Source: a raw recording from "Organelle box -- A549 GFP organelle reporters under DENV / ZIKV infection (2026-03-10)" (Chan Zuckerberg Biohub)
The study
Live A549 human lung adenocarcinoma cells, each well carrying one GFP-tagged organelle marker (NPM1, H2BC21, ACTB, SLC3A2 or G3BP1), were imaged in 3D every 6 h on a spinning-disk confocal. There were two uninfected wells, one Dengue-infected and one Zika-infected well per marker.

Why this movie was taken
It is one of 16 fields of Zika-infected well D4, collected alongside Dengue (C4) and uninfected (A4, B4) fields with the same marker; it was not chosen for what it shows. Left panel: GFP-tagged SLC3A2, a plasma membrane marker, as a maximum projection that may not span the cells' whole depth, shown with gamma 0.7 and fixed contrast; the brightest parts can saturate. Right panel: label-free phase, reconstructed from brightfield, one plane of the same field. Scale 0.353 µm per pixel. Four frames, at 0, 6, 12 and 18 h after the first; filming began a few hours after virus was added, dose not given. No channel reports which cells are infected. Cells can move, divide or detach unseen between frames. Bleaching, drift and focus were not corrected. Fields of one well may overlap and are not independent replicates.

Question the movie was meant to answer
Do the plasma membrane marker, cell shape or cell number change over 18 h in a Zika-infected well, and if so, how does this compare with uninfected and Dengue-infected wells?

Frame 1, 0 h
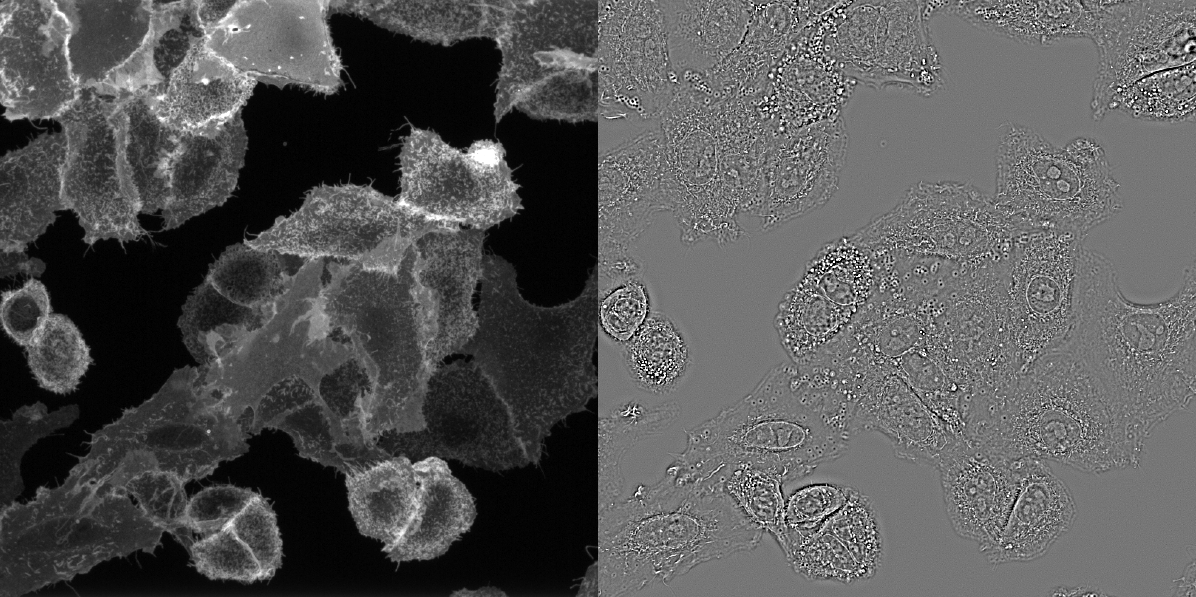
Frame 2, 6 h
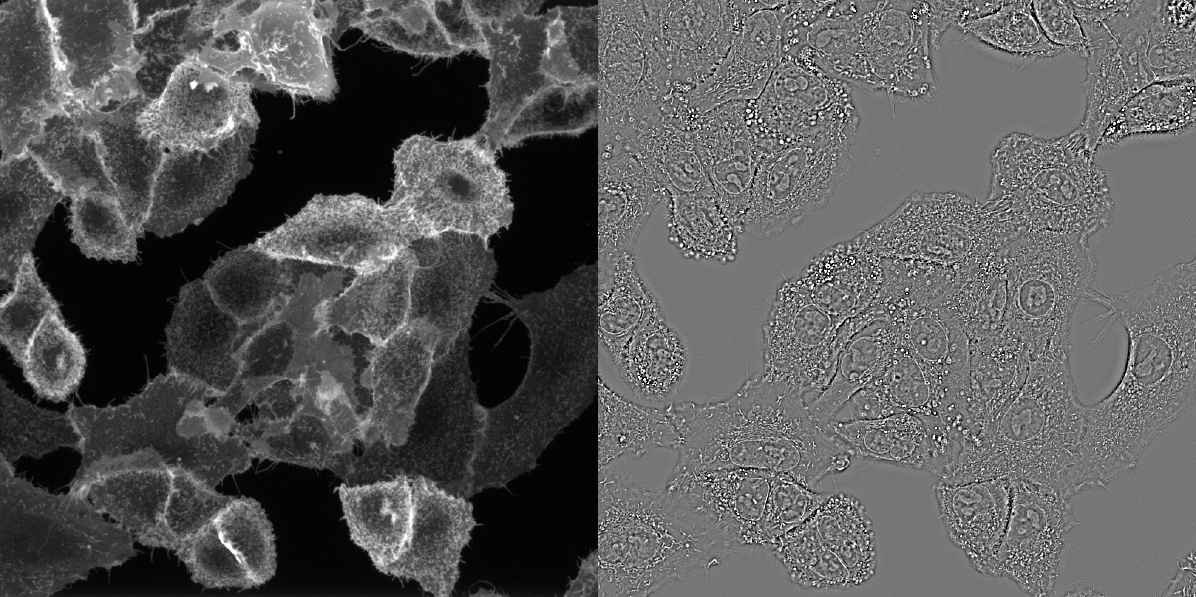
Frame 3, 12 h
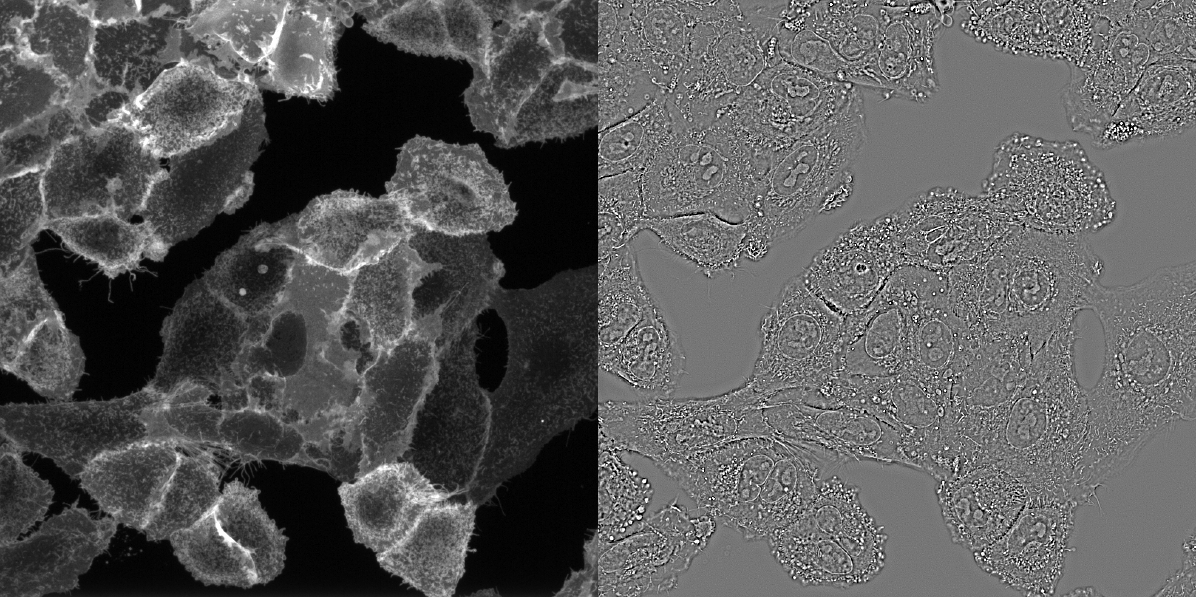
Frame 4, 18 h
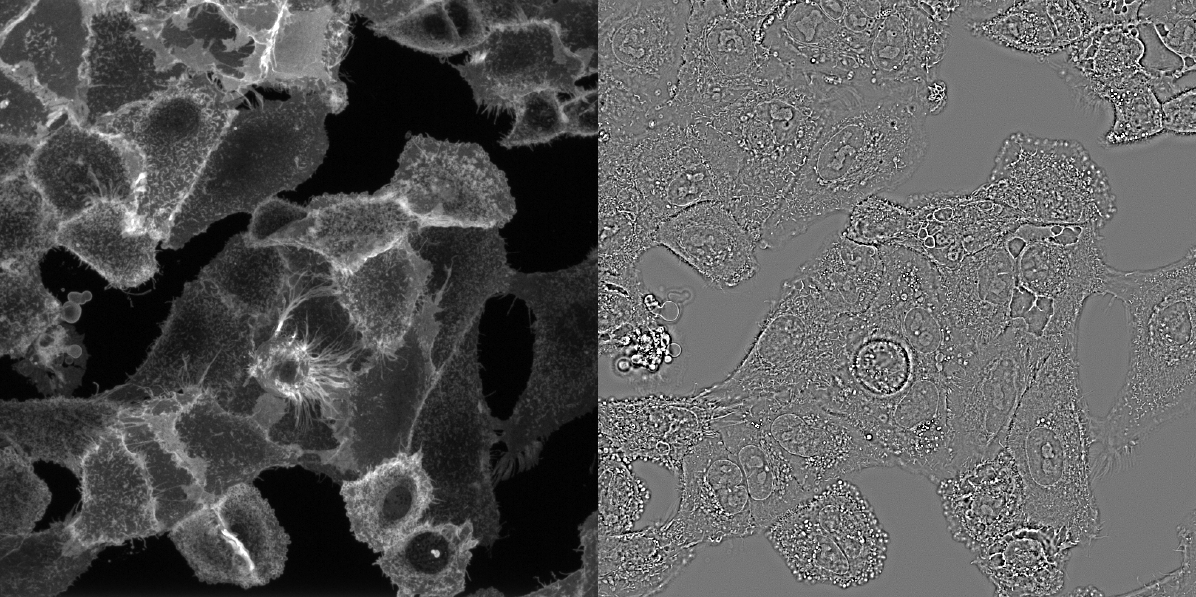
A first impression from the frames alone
Clear vacuole-like compartments without an SLC3A2 rim accumulate late in a cell that stays attached. Seen: one cell holds elongated, smooth-edged clear compartments in phase at 12 h. By 18 h there are more, and they extend into a narrow, sharply outlined end that was not distinct before. SLC3A2 follows the cell outline, but I see no matching rim around the small compartments. Known: Zika can cause ER-derived vacuoles in other cells (PMC6971992). Inference: surface-derived macropinosomes might be expected to carry SLC3A2 at first, so a missing rim favours an ER or other internal origin. It does not prove one, because cargo can be sorted away and the fluorescence planes may miss the compartments. The background does not mention vacuolation.

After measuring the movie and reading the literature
Clear cavities appear late in virus-exposed cell islands
Sharply outlined clear cavities appeared in or beside attached lung cells at 12-18 h in all three fields examined from virus-exposed wells (two Zika, one Dengue) and in none of three uninfected fields, but this is too few to show that virus caused them, and the images cannot tell vacuoles inside cells from fluid spaces between cells.

What could not be tested comes first: which cells are infected, what the cavities are made of, and whether they occur more often in infected wells by blind count. Both automatic counts failed.

What is seen is real in the images. The cell at the top of the central island shows no rimmed clear compartments at 0 or 6 h, a few wedge-shaped ones at 12 h and several rounded or faceted ones at 18 h. Four of four outlined in it have strong phase rims.

Two parts of the first description need correcting. The 'narrow end' is probably a separate, dimmer cell: SLC3A2 is 2.8-fold lower across a sharp line, and the compartments stop there. And the cell is not alone: angular spaces surround a neighbour and open between cells elsewhere in the field. All four sampled neighbour spaces carry SLC3A2 signal well above the void, so they are covered by membrane.

No SLC3A2 rim stood out in eight of eight outlines, but the test reliably finds only bright rims. It does not favour ER origin by much.

Cavities were seen in 3 of 3 virus-well fields, including the one that raised the question, and 0 of 3 uninfected fields. By well this is 2 of 2 against 0 of 2, unblinded. One control matched cell cover at 18 h, but not at 12 h, and two stayed sparser. The Dengue example is one cell with radial struts, not the same form. The step from cavities to blebs was seen once, in ZIKV_5, without proof that it is one cell.

Against my reading: two neighbour outlines lack a phase rim, several centres are no darker than background, and interiors are textured.

Could the processing produce this? The maximum projection can hide or mix rims and cannot tell a roof from a floor. It cannot create cavities in the phase panel, which is one plane. That plane could reveal or lose cavities if cells change height; steady background and late registration make this less likely, not impossible.

I put virus-linked change at about 50%, and leave vacuole against between-cell space undecided. The nearest paper opened is PMC6971992, on ER-derived vacuoles in Zika-infected cells; the primary report was not readable. At most this is a new setting for a known effect. The z-stacks and a blind score of all 63 fields would decide it.

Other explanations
For IDENTITY in the named cell (sums to 100%):
1. ER-derived, paraptosis-like vacuoles, 30%. For: precedent in Zika-infected cells; rounded shapes near the nucleus; no bright SLC3A2 rim. Against: angular border-following spaces nearby; no ER marker.
2. Other internal vacuoles (macropinosome/methuosis or swollen endolysosome), 25%. For: drug-induced methuosis is known in A549 (abstract). Against: no bright rim, though weak rims would be missed.
3. Spaces between or under cells after shrinkage or retraction, 35%. For: in ZIKV_5 at 12 h they follow a cell border; the named compartments sit beside a cell-cell line; DENV_0 shows radial struts round a condensed centre. Against: no bright SLC3A2 along most walls; rounded shapes in the named cell.
4. Phase-plane or reconstruction effect, 10%. For: one plane, and cells can change height. Against: localised change, stable background, three separate movies.

For CAUSE (sums to 100%): virus-linked 50%; non-viral local stress, crowding or well effect 40%; plane or reconstruction effect 10%.

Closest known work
NEAREST OPENED: PMC6971992 (passages), a review saying Zika-infected cells form extensive ER-derived vacuoles followed by paraptosis-like death, citing Monel 2017. Same: clear compartments in a Zika setting. Different: infection and ER origin are established there and not here. What is left as new: only that cavities, some following cell borders, were seen label-free in A549 fields of Zika and Dengue wells at 12-18 h of filming.

Monel 2017, PMC5470047: primary report, not in the open collection, NOT read.

PMC9555206 (passages): Zika-associated vacuoles in neural progenitors by electron microscopy, at 9-16 h and more at 72 h; says the earlier work used HeLa, fibroblasts and astrocytes. Different cells and scale.

PMC7508361 (passages): paraptosis-like vacuolization in Zika-infected myoblasts at 48 h. Different cells.

PMC9431523 (passages): Zika cytopathic effect in A549 by impedance and light microscopy; passages returned do not mention vacuoles.

PMC13288479 (word search): Zika and West Nile aggresomes, including A549; no match for 'vacuol'.

PMC11496782 (passages): label-free phase imaging after virus infection; no vacuole passage returned.

PMC9267113 (abstract only, not opened): drug-induced methuosis in A549, no virus.

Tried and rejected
Smooth-patch detector: missed most visible compartments and marked other things. Its counts over 0/6/12/18 h were 4, 9, 12, 10 (main), 1, 1, 6, 3 (ZIKV_5), 6, 5, 11, 7 (DENV_0), 1, 1, 3, 1 (U2_14), 0, 0, 1, 2 (U1_12), 0, 2, 4, 1 (U2_6). They are not used; note that they are nonzero at 0 h in virus wells and in controls. Closed-rim detector: zero everywhere, including obvious cases. Flood-fill rim test failed because regions merged. The '12h ball/dot' controls in a check were filled spots and gave negative rim excess, so they did not validate the test; synthetic rings did, for bright rims only. The first void box in a check fell partly on cells (0.116) and is ignored; the other gave 0.002. A folder other3 existed that I had not opened through the tool; only its file names were listed and it was not used.

